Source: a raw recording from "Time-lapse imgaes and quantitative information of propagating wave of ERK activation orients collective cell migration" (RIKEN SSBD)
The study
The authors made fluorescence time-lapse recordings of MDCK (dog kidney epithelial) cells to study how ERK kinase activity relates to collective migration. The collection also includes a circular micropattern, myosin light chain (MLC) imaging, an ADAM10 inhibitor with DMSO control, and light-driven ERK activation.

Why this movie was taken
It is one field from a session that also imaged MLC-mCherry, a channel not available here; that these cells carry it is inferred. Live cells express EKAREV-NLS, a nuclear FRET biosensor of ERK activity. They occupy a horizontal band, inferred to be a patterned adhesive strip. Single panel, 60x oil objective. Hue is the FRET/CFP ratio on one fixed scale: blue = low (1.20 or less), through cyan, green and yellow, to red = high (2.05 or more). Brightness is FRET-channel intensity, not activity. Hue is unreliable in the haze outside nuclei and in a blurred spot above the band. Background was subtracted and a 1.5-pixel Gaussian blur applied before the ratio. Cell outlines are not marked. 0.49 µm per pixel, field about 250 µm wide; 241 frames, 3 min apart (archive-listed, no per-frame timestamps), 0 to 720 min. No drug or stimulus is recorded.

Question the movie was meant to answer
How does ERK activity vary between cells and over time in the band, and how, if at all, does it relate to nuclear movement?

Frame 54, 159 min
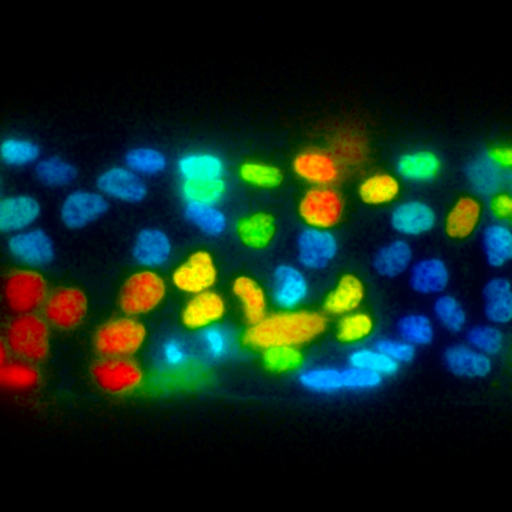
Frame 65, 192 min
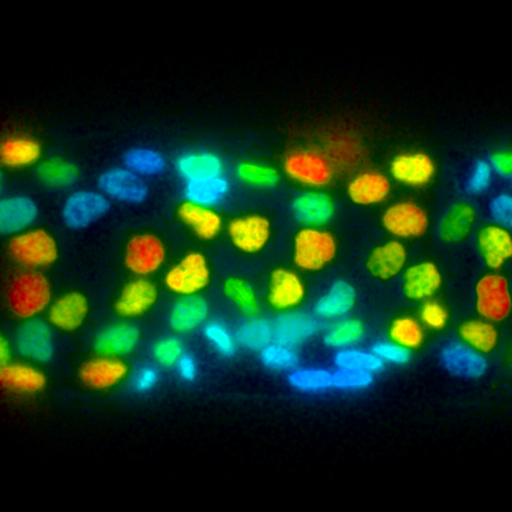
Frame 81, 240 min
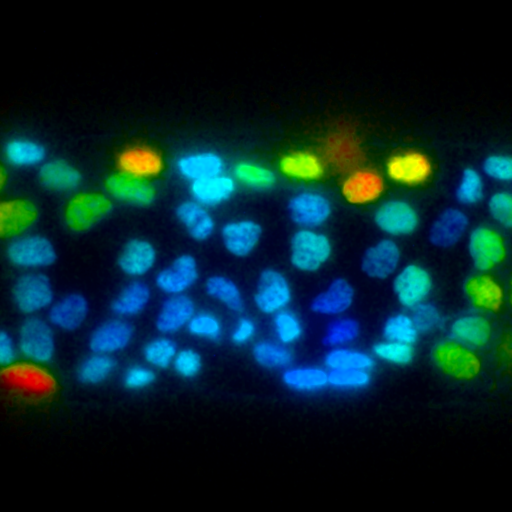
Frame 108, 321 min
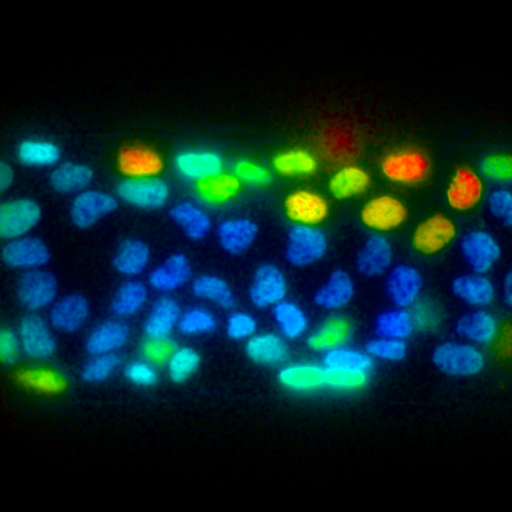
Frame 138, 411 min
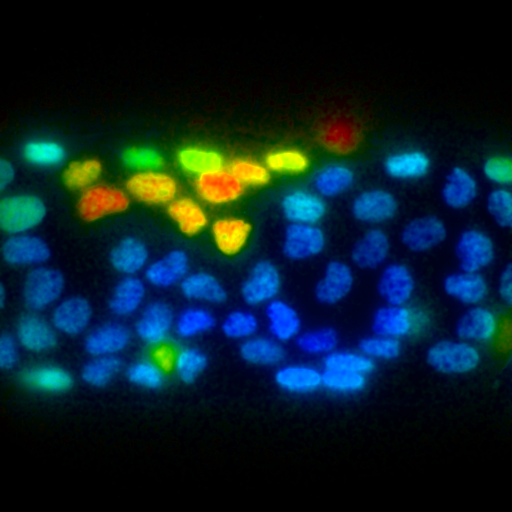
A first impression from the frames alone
ERK relay repeatedly fails at one contact, and in both directions. Seen: the outer nucleus fires strongly at about 144-162, 306-321, 432 and 576 min. The inner one, apparently touching it, is still low at 162 and high by 183. It stays low at 306-348, rises only faintly at about 450, and stays low at 576-615. The failure then reverses: the inner nucleus is high at 636-657 while the outer stays low, and the outer fires only by 678. From 204 to 225 min the two are also out of phase. Refractoriness is a poor explanation for the inner cell's silence at 306, 432 and 576, because it had been near the floor for about an hour or more before each round. The notes treat skipping as scattered and mostly temporary. Here the same contact seems to block or delay relay over many hours, which would make the wave path depend on specific cell pairs as well as timing. Possible causes are weak junctional or mechanical coupling, low receptor or ligand, nuclei that are close while their cells are not true neighbours, or a different apicobasal position.

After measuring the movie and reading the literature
Two adjacent cells repeatedly pulse out of step
Over 12 hours two closely neighbouring kidney-cell nuclei never switched ERK on within 30 minutes of each other in five chances, while each kept step with its other neighbours about as often as, or more often than, expected, but one hand-picked pair at the border of a busier edge zone cannot show that their contact is faulty.

First, what could not be tested: membranes, height and single-cell stimulation are unavailable, so no cause is shown. The likely source paper, Aoki et al. 2017, could not be read.

In this band of MDCK cells ERK rises in pulses that sweep through groups of cells. The first reader noticed two stacked nuclei near the upper margin that seemed not to pass the pulse on. That is confirmed. Tracked through all 241 frames, the outer cell fires at 129, 297, 414, 558 and 663 min and the inner only at 180 and 630. Ratios are unambiguous, for example 1.92 against 1.30 at 306 min. Three of five outer pulses have no inner pulse. Two rounds are delays of 51 and 33 min, and only the last runs in reverse. Drift and repeated frames are excluded, spacing is ordinary, and blur would make the two more alike.

Whether the contact is at fault cannot be decided. In its favour, the outer cell matched its other neighbours in 15 of 16 opportunities and the inner in 5 of 8, yet they matched each other in 0 of 5 within 30 min. This overturned my first explanation, a generally unresponsive receiver. The pair ranks worst of 44 at that window, look-elsewhere p=0.011. Against it, p is 0.11 to 0.89 at the four other windows, and 0.10 and 0.58 when the receiver's other neighbours are modelled. Failures do not significantly persist within pairs, and the circular island shows no consistent excess. These tests usually miss one or two planted blocked pairs, so a single bad contact is not excluded.

The explanation I favour, about 65%, is location plus selection. The upper rows pulse 5.7 times per 12 h against 3.0 in the middle and 3.3 in the lower rows, and this pair straddles that border. Other crossing contacts match in 0.45 of opportunities, against 0.66 within the upper rows. At that rate 0/5 has a 5% chance, unremarkable for a pair chosen by eye. At 297 and 558 min the inner cell's other listed neighbours were silent too. That the border causes the misses is inferred.

As context, the chance of firing within 12 min rises from 0.044 to 0.152, 0.355 and 0.636 with none, one, two or three recently fired neighbours, and similarly in the island up to three. This is correlational, and a published stochastic model already assumes neighbour-number dependence (PMC11902151). What remains new is one unreplicated pair; membrane imaging and light activation of one partner would settle it.

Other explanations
1. A lasting weak contact (junction, ligand, mechanics): about 15%. For: 0/5 against 20/24 with their other contacts at 30 min; rank 1 at four of five windows, 4th of 30 at 54 min. Against: significant after look-elsewhere at 1 of 5 windows and at neither window with the receiver's other neighbours modelled (p=0.10, 0.58); failures do not significantly persist within pairs (p=0.16-0.45). Power is low: 2 planted blocked pairs of 44 detected in 37% or 23% of trials, 8 in 99.5% or 82%, so one bad contact is neither shown nor excluded.
2. Cells not true neighbours, or different height: about 10%. Predicts the same data; untestable here.
3. Refractoriness alone: about 7%. Possible for the inner at 297 (117 min after its own onset; 28% of interior intervals are that short) and the outer at 630 (72 min after 558; edge 25th percentile 79). Not at 414 or 558, over 230 min after its last onset.
4. Inner cell generally unexcitable: about 2%. It fires twice; 23 also twice, 21, 22, 24, 26, 27 three times; but it matches its other contacts as expected.
5. Identity swap, drift or display artefact: about 1%.

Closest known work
PMC11902151 (passages read), nearest: stochastic cell-level model of MAPK/ERK fronts; activation time divides by number of inducing neighbours, with propagation failure, front spawning and refractory tails. Same: patchy relay and neighbour-number dependence without faulty contacts. Differs: simulation, whole-front failure, no tracked pairs. Left as new: only this unreplicated pair and a measured graded response.
PMC6387119 (passages read): review; stochastic ERK firing with ADAM-dependent spread, MDCK waves. Same system; no per-contact statistics in passages read.
PMC8548211 (passages read): MDCK leader-to-follower ERK waves, redundant EGFR ligands. No per-contact transmission in passages read.
PMC11308913 (passages read): ARCOS event detection and randomisation in MCF10A; clusters, not pairs.
Hino 2020, Boocock and Aoki 2013/2017: not opened, known only through citations.

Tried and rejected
Withdrawn from my first draft after a check: (a) that the failures were receiver-wide; contact-by-contact counts contradict it. (b) That one active neighbour has no effect. The time-ordered test gives P(onset in next 12 min) 0.044, 0.152, 0.355, 0.636 for 0, 1, 2, 3 recently fired neighbours (shifted control about 0.09; for one neighbour 95% range 0.066-0.114), and Figure1G 0.072, 0.292, 0.432, 0.615, then 0.444 (4 of 9) for four. My earlier count (23% against 24% shifted; Figure1G 14% against 44%) let later firing define the classes and was biased. (c) That cells near either margin pulse more; only the upper rows do.
Other attempts: raw co-firing rank (ignores local wave presence); 28 um neighbour cut-off (missed neighbours, replaced by 35 um). A check's re-run p-values used only 10 simulations and are not cited. Figure1G tracks are fragmented (43 of 127 near full length). Not testable: shared border, height, MLC, light activation.

